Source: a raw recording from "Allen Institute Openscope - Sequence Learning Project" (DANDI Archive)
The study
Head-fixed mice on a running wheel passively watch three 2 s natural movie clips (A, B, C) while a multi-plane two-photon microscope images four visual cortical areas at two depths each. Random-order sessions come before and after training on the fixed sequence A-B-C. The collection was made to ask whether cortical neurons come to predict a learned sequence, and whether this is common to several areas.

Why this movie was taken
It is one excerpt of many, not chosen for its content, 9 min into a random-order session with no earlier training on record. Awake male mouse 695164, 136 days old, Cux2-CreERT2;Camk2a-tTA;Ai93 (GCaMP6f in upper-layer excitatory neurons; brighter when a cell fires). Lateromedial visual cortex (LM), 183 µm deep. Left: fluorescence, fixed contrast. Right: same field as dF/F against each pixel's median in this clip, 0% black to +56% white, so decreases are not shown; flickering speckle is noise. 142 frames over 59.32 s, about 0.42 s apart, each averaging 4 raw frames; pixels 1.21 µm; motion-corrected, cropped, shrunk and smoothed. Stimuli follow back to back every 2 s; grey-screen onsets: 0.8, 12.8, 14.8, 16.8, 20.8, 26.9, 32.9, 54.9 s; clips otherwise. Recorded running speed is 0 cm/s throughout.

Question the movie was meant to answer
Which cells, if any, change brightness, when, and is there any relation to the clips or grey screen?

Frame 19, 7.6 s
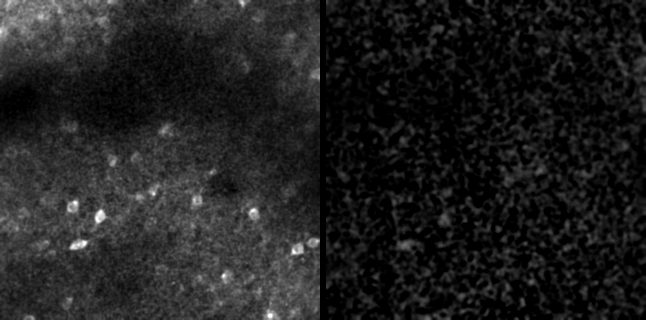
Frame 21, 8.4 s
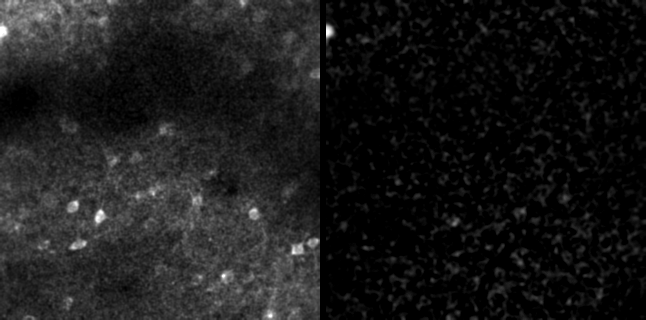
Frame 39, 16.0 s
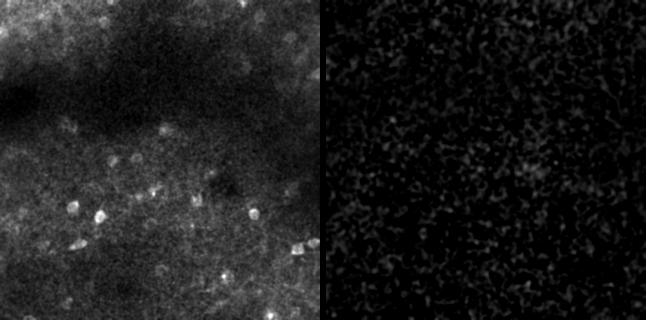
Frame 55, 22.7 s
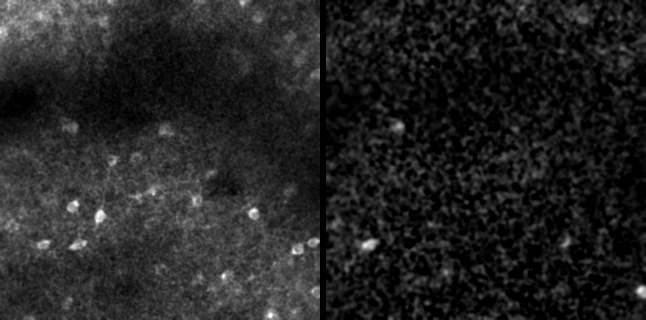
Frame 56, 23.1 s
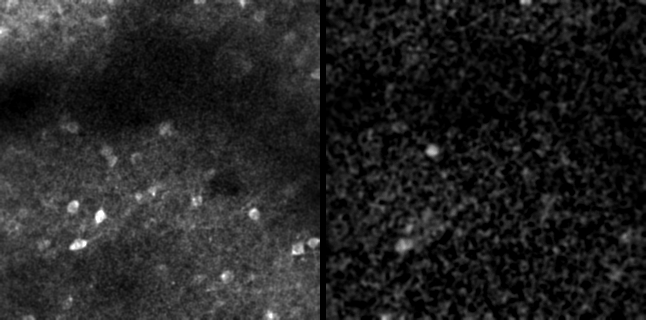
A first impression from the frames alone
Late-B response before training that could pass for prediction of C. The neuron fires at the end of all nine B clips and at no other time, whatever follows. Its calcium often peaks or lingers into the next stimulus, for example still raised at 5.0 s and 47.1 s in C and at 55.5 s in grey. After A-B-C training, a window placed around C onset would count this as anticipation of C. The timing is observed; the risk for later analysis is inference.

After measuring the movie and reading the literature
Neuron fires at the end of clip B
In an untrained mouse, one visual-cortex neuron lit up at the end of all nine showings of clip B in one minute and after none of twenty other stimuli; its slow calcium glow spills into whatever comes next, so in a trained animal it might be mistaken for a prediction, though that mistake was not tested here.

What could not be tested comes first. The clip images, the exact frame-time convention, the raw 9.5 Hz frames and the rest of the session are not here, and this soma lies outside the crop in the only other movie of the field. The cause of the response and any effect on an analysis of prediction are therefore inferred.

What is seen is clean. This LM neuron brightens at 9 of 9 endings of clip B (19 to 116% dF/F, noise 4%) and at 0 of 20 other stimuli; no label shuffle of 20,000 matched that. Four of those Bs preceded another B, three C, one A and one grey, and the order was random with no training on record, so prediction of C is not a sensible account. Motion is excluded by measurement: shifts at the peaks are at most 0.2 pixel, surrounding pixels rise 5% at most, and the shift measure recovers imposed shifts.

'End of B' needs a caveat. Four-frame averaging (0.42 s) blurs the boundary, and in 6 of 9 trials the peak frame is labelled just after B ended. In the three large events the rise is already in the frame labelled 1.8 s into B, and the unsaturated dendrite is brighter there than in the next frame. I favour drive by B's last images (about 78%) over a B-specific offset response (about 19%). Averaging and display saturation could shift the apparent timing and flatten the largest peaks; they could not create the selectivity. A one-minute excerpt could overstate reliability.

The first reader's warning is sound as logic: signal stays above noise for up to 1.1 s of the next stimulus in large events. But nobody is shown to use such a window, and the random order here is itself the control.

Training evidence is mixed. The cell's dendrite, aligned by an 8-pixel shift, shows no event of the former large size, yet is higher at ends of B than at ends of A or C (10 vs 19, p = 0.0015; 1% of control patches reach it). This was tested post hoc and corrects my earlier reading that the response vanished. A second B cell at the left edge went from 7 of 9 to 1 of 10, and an end-of-A cell from 2 of 6 to 5 of 10. With one excerpt each, none of this measures learning.

Nearest known work, opened: brief, precisely timed natural-movie episodes with variable gain (PMC8397750), and anticipation-like activity in naive or baseline mice (PMC13496207; PMC10849505). What remains new is one LM example at a clip boundary. It is ordinary biology and a reminder to deconvolve and to use random-order controls.

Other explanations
(1) B-specific offset or cut response, about 19%. For: 6 of 9 peaks labelled after B ends. Against: A and C endings evoke nothing (0 of 11 with grey excluded); 3 large events begin in a frame labelled inside B. Equally non-predictive.
(2) Prediction of C, under 1%: 6 of 9 events precede something other than C. A size dependence on the next clip is not excluded: 2 of the 3 largest precede C (p = 0.38, 3 vs 6 trials).
(3) Motion, brightness or arousal, about 1%. Frame shifts at the peaks are at most 0.2 px, while a 1 px shift would change this ROI by 5%; the shift measure recovers imposed 0.3 and 1 px shifts. Surrounding pixels rise 0 to 5% against 19 to 116%. Correlation with field brightness 0.12. Running zero (record); pupil and eye position not available.
(4) Another cell in the region of interest: not seen at the soma. It did contaminate my first dendrite mask, corrected in a check.

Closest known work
Nearest: PMC8397750 (opened). Mouse V1 L2/3 cells respond to repeated natural clips in brief, precisely timed episodes (median about 0.6 s) whose gain varies across trials and weeks. Same: one episode locked to a clip moment, variable size. Differs: V1, 30 s clip, no random clip order. What is left as new: one LM example at a clip's end.
PMC10619982 (opened, passages): 'movie-fields' in 97% of thalamo-cortical (LGN, V1, AM-PM) neurons. Same phenomenon, other areas; no clip-order question.
PMC13496207 (opened, passages): prestimulus ramping in medial visual cortex and PPC exists in naive mice and is not prediction. Same warning; there it is relaxation after a brief audiovisual stimulus.
PMC10849505 (opened, passages): V1 activity that looks like anticipation of the next sequence was present at baseline and unchanged by training. Same caution; different stimuli, with a grey gap.

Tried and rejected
Withdrawn: my first draft said the large responses disappear by late training. Re-measured, the dendrite is higher at 10 end-of-B points than at 19 ends of A or C (difference 0.094, p = 0.0015; 1% of 400 control patches as high; none of the four earlier windows, lowest p = 0.06). Maximum 0.19, against 0.72 to 0.73 for large events before training. So a weaker response probably persists.
Dendrite-before-soma rise: contamination by another B-responsive cell, gone in a check.
First scan missed the target cell and was discarded; the second finds it, but kept only 8 to 30 cells per movie.
Neighbours as examples: the left-edge cell is B-locked in 7 of 9 before training but 1 of 10 in training; the 'top' cell fires late in A in 2 of 6, then 5 of 10, with one event in C in each movie. Both are unreliable.
Frame-time convention: field onset and a C cell lean to centre labels; noisy, includes a running mouse.
Next-clip effect on size: p = 0.38.

